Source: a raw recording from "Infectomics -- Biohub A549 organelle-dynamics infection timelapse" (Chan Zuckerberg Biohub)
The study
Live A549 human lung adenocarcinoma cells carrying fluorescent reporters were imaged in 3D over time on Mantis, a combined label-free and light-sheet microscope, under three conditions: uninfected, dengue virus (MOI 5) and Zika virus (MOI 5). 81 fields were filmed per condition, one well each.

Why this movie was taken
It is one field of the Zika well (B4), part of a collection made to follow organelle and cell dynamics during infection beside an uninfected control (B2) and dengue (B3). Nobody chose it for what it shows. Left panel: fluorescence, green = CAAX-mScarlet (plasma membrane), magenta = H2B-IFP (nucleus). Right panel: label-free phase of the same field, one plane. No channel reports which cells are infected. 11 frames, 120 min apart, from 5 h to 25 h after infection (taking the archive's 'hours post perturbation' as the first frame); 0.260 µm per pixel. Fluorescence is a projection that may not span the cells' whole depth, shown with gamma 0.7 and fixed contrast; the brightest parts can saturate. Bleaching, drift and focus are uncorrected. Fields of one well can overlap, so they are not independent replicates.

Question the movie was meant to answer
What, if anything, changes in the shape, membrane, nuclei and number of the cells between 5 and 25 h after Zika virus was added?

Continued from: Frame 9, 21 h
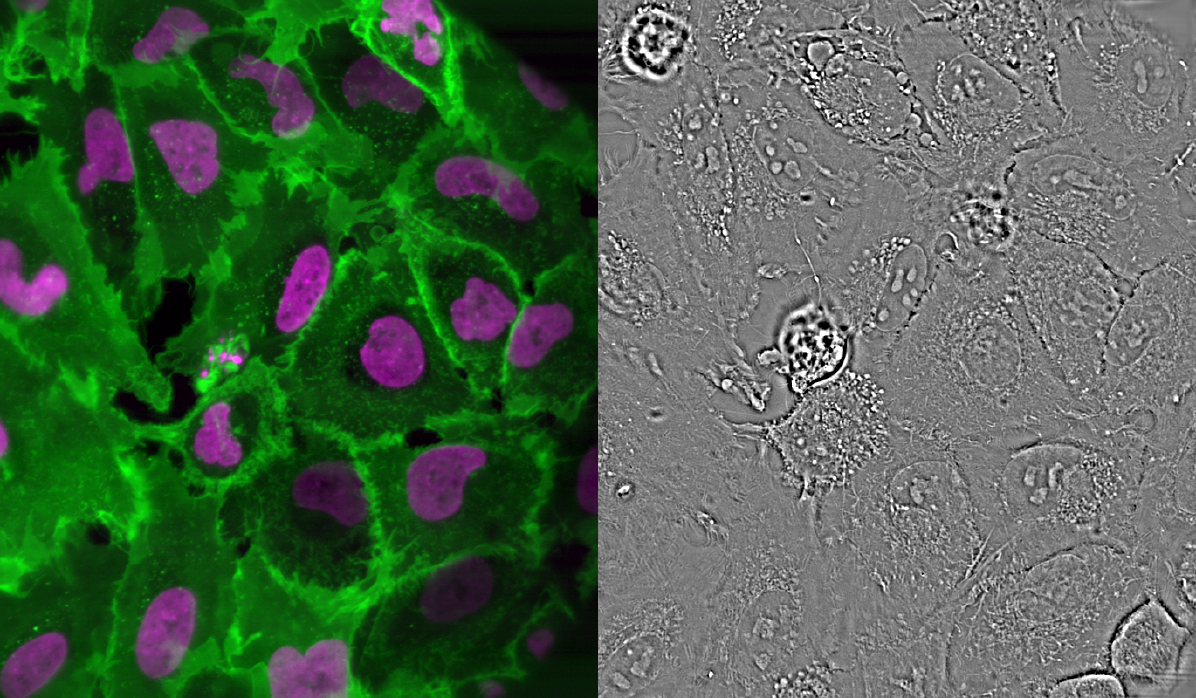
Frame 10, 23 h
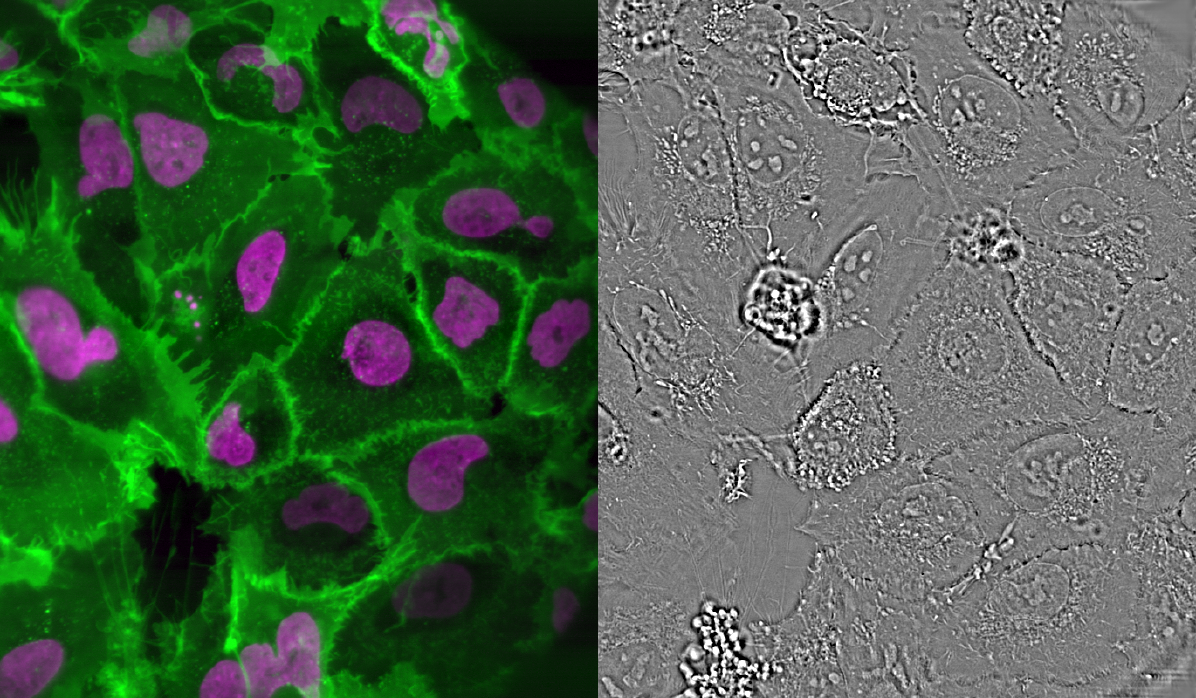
Another cell has probably died while the layer finishes sealing the earlier wounds. Below the compact cell a new hole of about 415 µm², crossed by taut membrane fibres, has opened, and phase shows a grape-like cluster of refractile blebs nearby. This fits apoptotic contraction, although I see no H2B-IFP fragments in the cluster; they may lie outside the projection. Which cell died is less clear. The large oval nucleus there at 21 h is gone from its place, but a nucleus now at the lower border could be the same one displaced, and a patch of bright granules already lay at that border at 21 h.

The older corpse now shows only a few H2B beads and little CAAX, yet remains strongly refractile in phase. Neighbouring lamellae have closed around its site, so they have probably pushed it above the layer rather than digested it.

The compact cell is still attached, with a continuous spiky border, but it remains drawn in and densely granular around a small, indented nucleus, so it has not recovered its spread shape. The vacuolated cell has fewer large vacuoles and looks more contracted and granular, as does its bright-bordered neighbour with a deeply lobed nucleus. Two nuclei now carry rounded lobes, one on a narrow neck, through squeezing or lamina weakness. The sharp-edged lower-corner cells have flattened, as respreading daughters would. Deaths are accumulating late, but Zika remains only a candidate cause.

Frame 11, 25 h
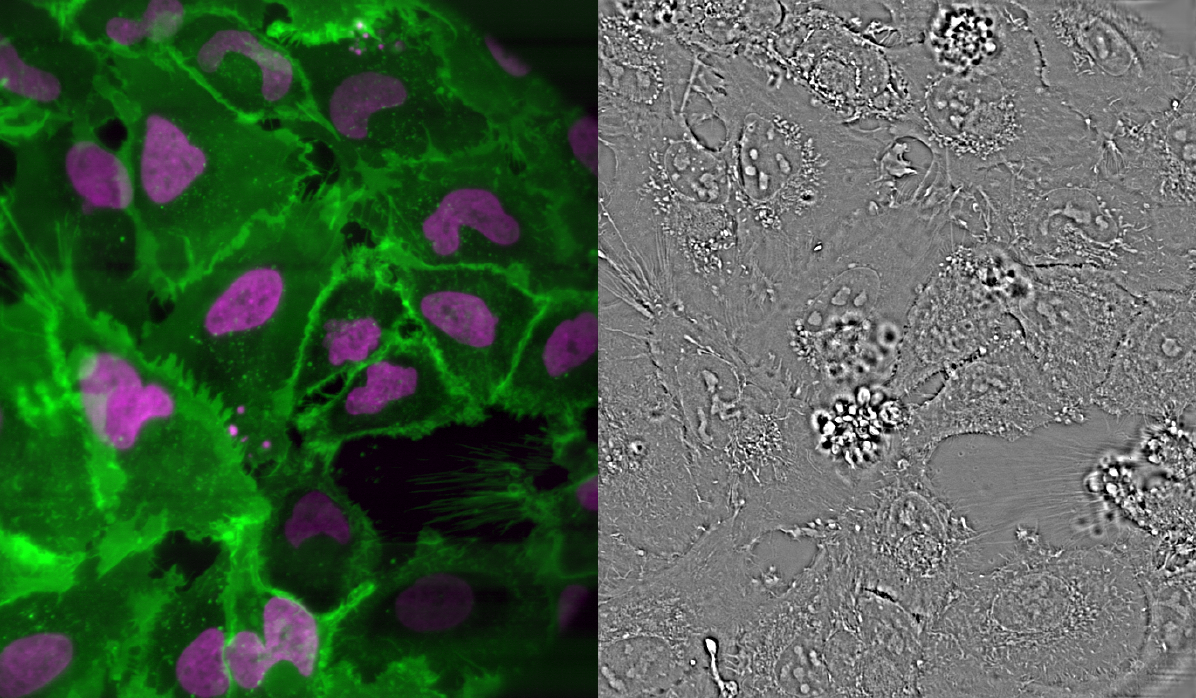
More cells are lost in this interval than in any before it, probably three, while another divides. The compact cell is now a blebbed cluster with H2B-IFP beads, and the bright-bordered upper cell with the deeply lobed nucleus has been replaced by a similar body with H2B specks; both fit apoptosis. Its vacuolated neighbour is still in place, granular and curled around a crescent nucleus with unfragmented chromatin. The kidney-nucleus cell has left a hole of about 1,180 µm² where retraction fibres point to a mass of refractile blebs at the field edge. It probably contracted and died, although I see no fragmented chromatin there, and cells rounding for mitosis can leave fibre-crossed holes too.

The round central nucleus has been replaced by two smaller, mottled nuclei with a new, gapped membrane border between them, most likely daughters. The older hole has shrunk from about 415 to 50 µm² as neighbours spread, and the grape-like cluster has disappeared, as a loose corpse might.

Over 20 h, motility, division and resealing persisted, with one probable loss by 17 h and clear deaths from 19 h onward. Zika-induced killing is possible, but in other work A549 apoptosis with epidemic strains appears mainly by 48 h, and with a faster strain in about a tenth of infected cells at 24 h (PMC6912272). Without an infection marker, crowding, imaging stress or ordinary turnover remain possible.

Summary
A549 cells keep a sheet intact by crawling, adhering, dividing and replacing lost neighbours. From 5 to 9 h, cells pushed CAAX-mScarlet-lined lamellae into the gap and pulled in their rears, leaving retraction fibres. Two probable divisions followed by 11 and 13 h, and by 15–17 h spreading and overlapping cells had closed most openings. Movement and crowding probably bent many nuclei. The first probable loss came by 17 h, when a spiky, CAAX-rich cell was replaced by a round refractile body that carried H2B-IFP specks at 19 h. Clear deaths appeared at 19 h: two cells shrank or disappeared, and one left CAAX-lined blebs with H2B fragments, which fits apoptosis. Neighbours crawled over these sites by 21–23 h and probably displaced the corpses above the layer. Another cell was probably lost by 23 h and about three more by 25 h, two of them leaving H2B beads or specks. New paired nuclei suggest that division continued to 25 h.

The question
The movie answers this partly. It shows what changes, but not whether Zika causes it. Cells spread and close the gap (5, 11 and 15 h), then some contract, bleb and detach (17–25 h), with membrane-lined blebs, fragmented H2B and fibre-crossed holes. Several surviving nuclei are strongly curved at 21 and 25 h, although notched or lobed ones existed at 5 and 11 h. About twenty nuclei are in view at both ends; deaths, probable divisions and traffic across the edges make net count uninformative. H2B dims about as much in three uninfected fields, so bleaching probably explains it. Those fields also contain loose corpses, but I saw no cell in them bleb and leave a hole between 15 and 25 h, while two other Zika fields gained refractile bodies from 19 h. This favours a late difference between wells, yet the sample is small and unmarked. In other work, A549 apoptosis with epidemic Zika strains is detected mainly by 48 h, and with a faster strain in about a tenth of infected cells at 24 h (PMC6912272), so the cause stays open.

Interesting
1. Some nuclei curve around granular cytoplasm. From 17 to 23 h a kidney-shaped nucleus has granules beside its notch, and that cell is probably lost by 25 h, when four other nuclei are deeply concave. I saw none like these in three uninfected fields at 25 h, though one had a notched nucleus at 21 h. In other work on astrocytoma cells, the compact ER viroplasm that Zika builds beside the nucleus typically bends it into a bean shape by 24 h (PMC8699624). The shape is clear, the link only suggestive, because crowding also bends nuclei. Stain viral envelope or double-stranded RNA with ER and vimentin markers, and score curvature blind in wells B2 and B4.

2. Deaths cluster: the oval cell, the compact cell touching its corpse, and probably a cell below it were all lost. This could reflect local viral spread, signals from dying cells or shared stress. Confidence is low with so few deaths. Test clustering across all fields, with an infection reporter and a caspase inhibitor.

3. The oval cell's perinuclear granules look denser by 15 h, before its death, but a ring was already present at 5 and 11 h. They may mark a stressed cell before or independently of infection. Confidence is low; follow lysosome and lipid-droplet dyes with a caspase reporter.

